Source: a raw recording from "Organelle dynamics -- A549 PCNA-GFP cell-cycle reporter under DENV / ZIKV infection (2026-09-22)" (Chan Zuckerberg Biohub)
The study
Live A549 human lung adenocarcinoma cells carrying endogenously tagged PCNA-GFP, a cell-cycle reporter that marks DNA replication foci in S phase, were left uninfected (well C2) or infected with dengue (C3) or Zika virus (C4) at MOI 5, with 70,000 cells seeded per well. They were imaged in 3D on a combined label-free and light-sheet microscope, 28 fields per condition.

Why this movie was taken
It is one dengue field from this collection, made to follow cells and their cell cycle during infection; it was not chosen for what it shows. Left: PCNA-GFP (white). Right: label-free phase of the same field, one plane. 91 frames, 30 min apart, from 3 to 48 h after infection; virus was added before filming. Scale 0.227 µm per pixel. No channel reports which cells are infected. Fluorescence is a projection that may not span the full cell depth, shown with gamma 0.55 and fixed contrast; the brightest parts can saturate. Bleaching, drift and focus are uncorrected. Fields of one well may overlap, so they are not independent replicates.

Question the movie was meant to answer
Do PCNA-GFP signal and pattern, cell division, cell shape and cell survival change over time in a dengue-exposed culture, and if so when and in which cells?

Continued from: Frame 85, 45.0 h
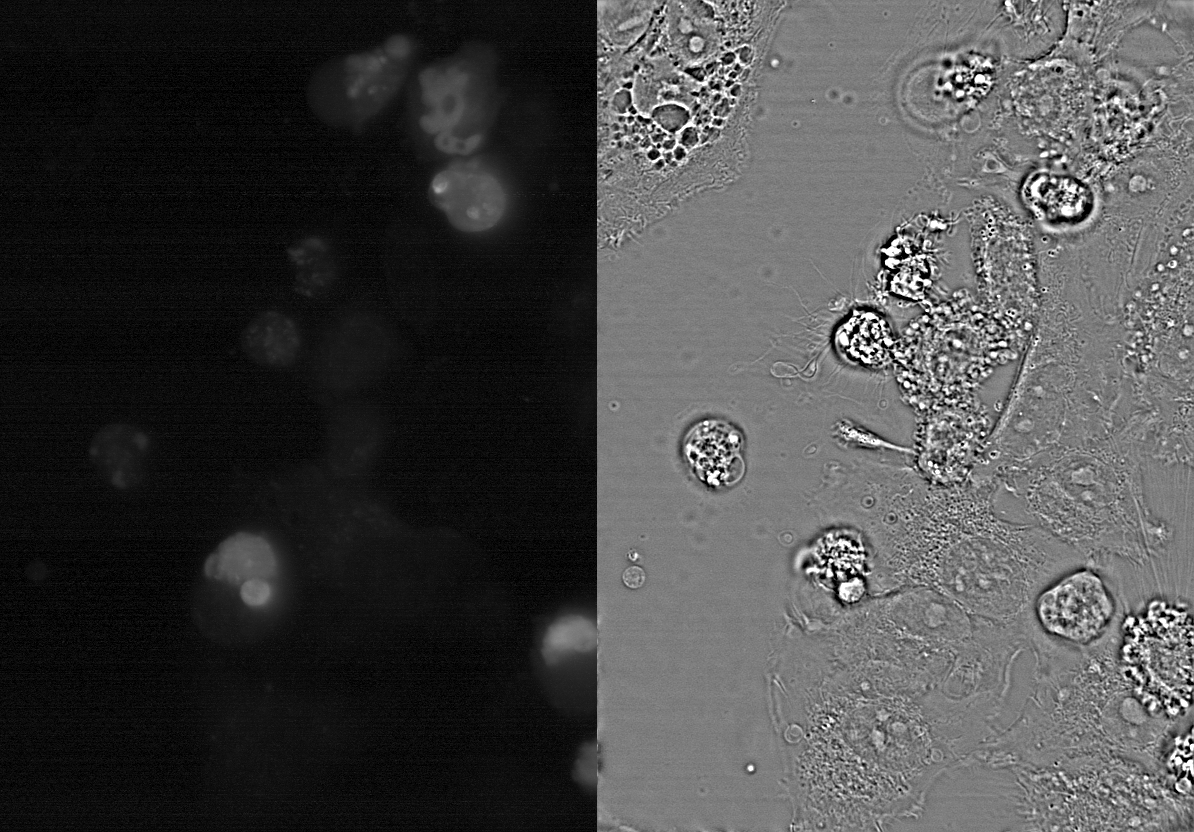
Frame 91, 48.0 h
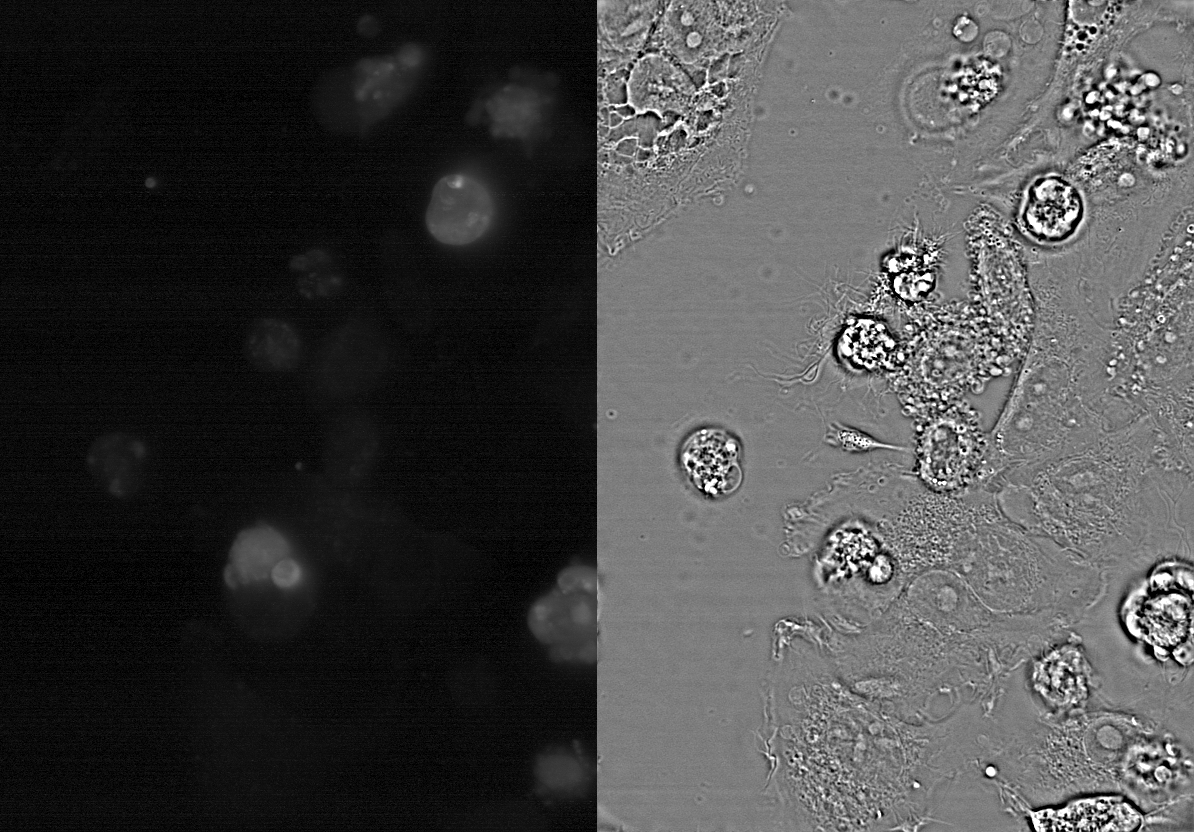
Apoptosis is confirmed in the brightest survivor and now also takes the cell with the lobed nucleus. In the brightest survivor, the compact PCNA cap splits into many smooth bodies by 45.5 h. By 48.0 h the blebs are fewer and larger and PCNA-GFP fills the corpse more evenly, suggesting that internal barriers are failing before full lysis.

The lobed-nucleus cell is still spread at 45.0 h, pulls in by 45.5 h and is a mass of blebs by 46.0 h, its PCNA now a blurred remainder. Its contorted nucleus may have been an early sign of damage. A granular, PCNA-poor cell at the lower edge is still spread at 45.5 h, has withdrawn from its footprint by 46.0 h and is a blebbing ball at 46.5 h. It does not re-spread and is compact by 47.5 h, so apoptosis is likelier than mitosis.

The upper-left cell stays spread as its vacuoles merge into large, irregular spaces around its nuclei, and other neighbours remain flat.

No division or clear S-phase foci appear. The last division I saw in this field was at 29.5–30.5 h, just before the wave of deaths, but attributing that shift to dengue requires the uninfected control.

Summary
PCNA, the replication clamp, is diffuse in nuclei outside S phase, gathers into foci on replicating DNA and spreads through the cell when the nuclear envelope opens at mitosis. Early on, the culture cycled. One nucleus with foci at 3.0 h finished S phase by 10.0 h and divided by 14.5 h, and three others entered S phase between 5 and 7 h. PCNA-poor cells also divided, from 8.0 h to a last division at 29.5–30.5 h.

The three later entrants diverged. One lost its foci by 18.0 h and probably went through mitosis at 19.5–20.0 h. The brightest still had foci when it rounded and blebbed at 22.5 h, and its nucleus fragmented by 23.5 h. The third, with a probable envelope rupture at 22.5 h, fragmented by 27.0 h. Deaths then accumulated, notably at 32–34.5 h, 39.5–40.5 h and 43–46.5 h. Both daughters of the original S-phase cell died, at 34.5 and 46 h, without a visible second S phase. Corpses swelled, and some dimmed or gained pale margins, consistent with secondary necrosis without clearance. At 48.0 h many corpses lie among cells that are still spread, some of them vacuolated.

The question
Partly. PCNA pattern, division, shape and survival all change. Foci are clear at 3.0, 8.5 and 22.5 h, but none are clear after 26.5 h. I saw no division after 30.5 h. Shape changes from mostly spread cells to rounded, blebbing or vacuolated ones, and survival falls from 22.5 h, as comparing 31.5 with 48.0 h shows. Deaths include two cells last seen in S phase, cells with smooth PCNA and PCNA-poor cells whose cycle stage is unreadable. Much of the signal change reflects death, cell thickness or possible bleaching.

Three uninfected fields from well C2 look different: S-phase foci and mitoses continue past 40 h, the cells fill the field, and deaths are few. A second field of the dengue well also fills with corpses. Imaging light alone is therefore an unlikely explanation, and the loss fits a dengue effect. However, this is one well per condition, the control fields began more crowded, and the movie cannot say which cells were infected. That needs infection staining and replicate wells matched for density.

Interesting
1. Two cells still had replication foci 16.5 and 19.5 h after entering S phase and then died. Each first went through a spell when most foci faded into the nucleoplasm, at 17.5–18.5 h in one and 20.5–22.0 h in the other, before sharp foci returned; in the second the return coincided with PCNA leaking into the cytoplasm. This could be fork stalling and restart, since stalled forks lose and then regain PCNA in drug-treated cells [PMC11765805]. The sequence is clear and envelope rupture is probable, but the cause is unknown. Test with γH2AX, RPA, EdU pulses, a cGAS or NLS reporter and uninfected cells at the same density.

2. The notched cell showed no foci from 3.0 to 44.5 h and then died. It may have been held in a long G1 or arrested in G2. I am confident that no lasting S phase was visible, but not of the stage. Test with a FUCCI or CDK2 reporter, p21 staining and DNA content.

3. Perinuclear vacuoles reversed in that cell by 38.5 h but enlarged through 48.0 h in the upper-left cell. They could be swollen ER, endosomes or macropinosomes. Small perinuclear vesicles also appear in uninfected cells, so a link to infection is only a guess. Test with ER and endosome markers, dextran uptake, PIKfyve activity and dengue NS3 staining.

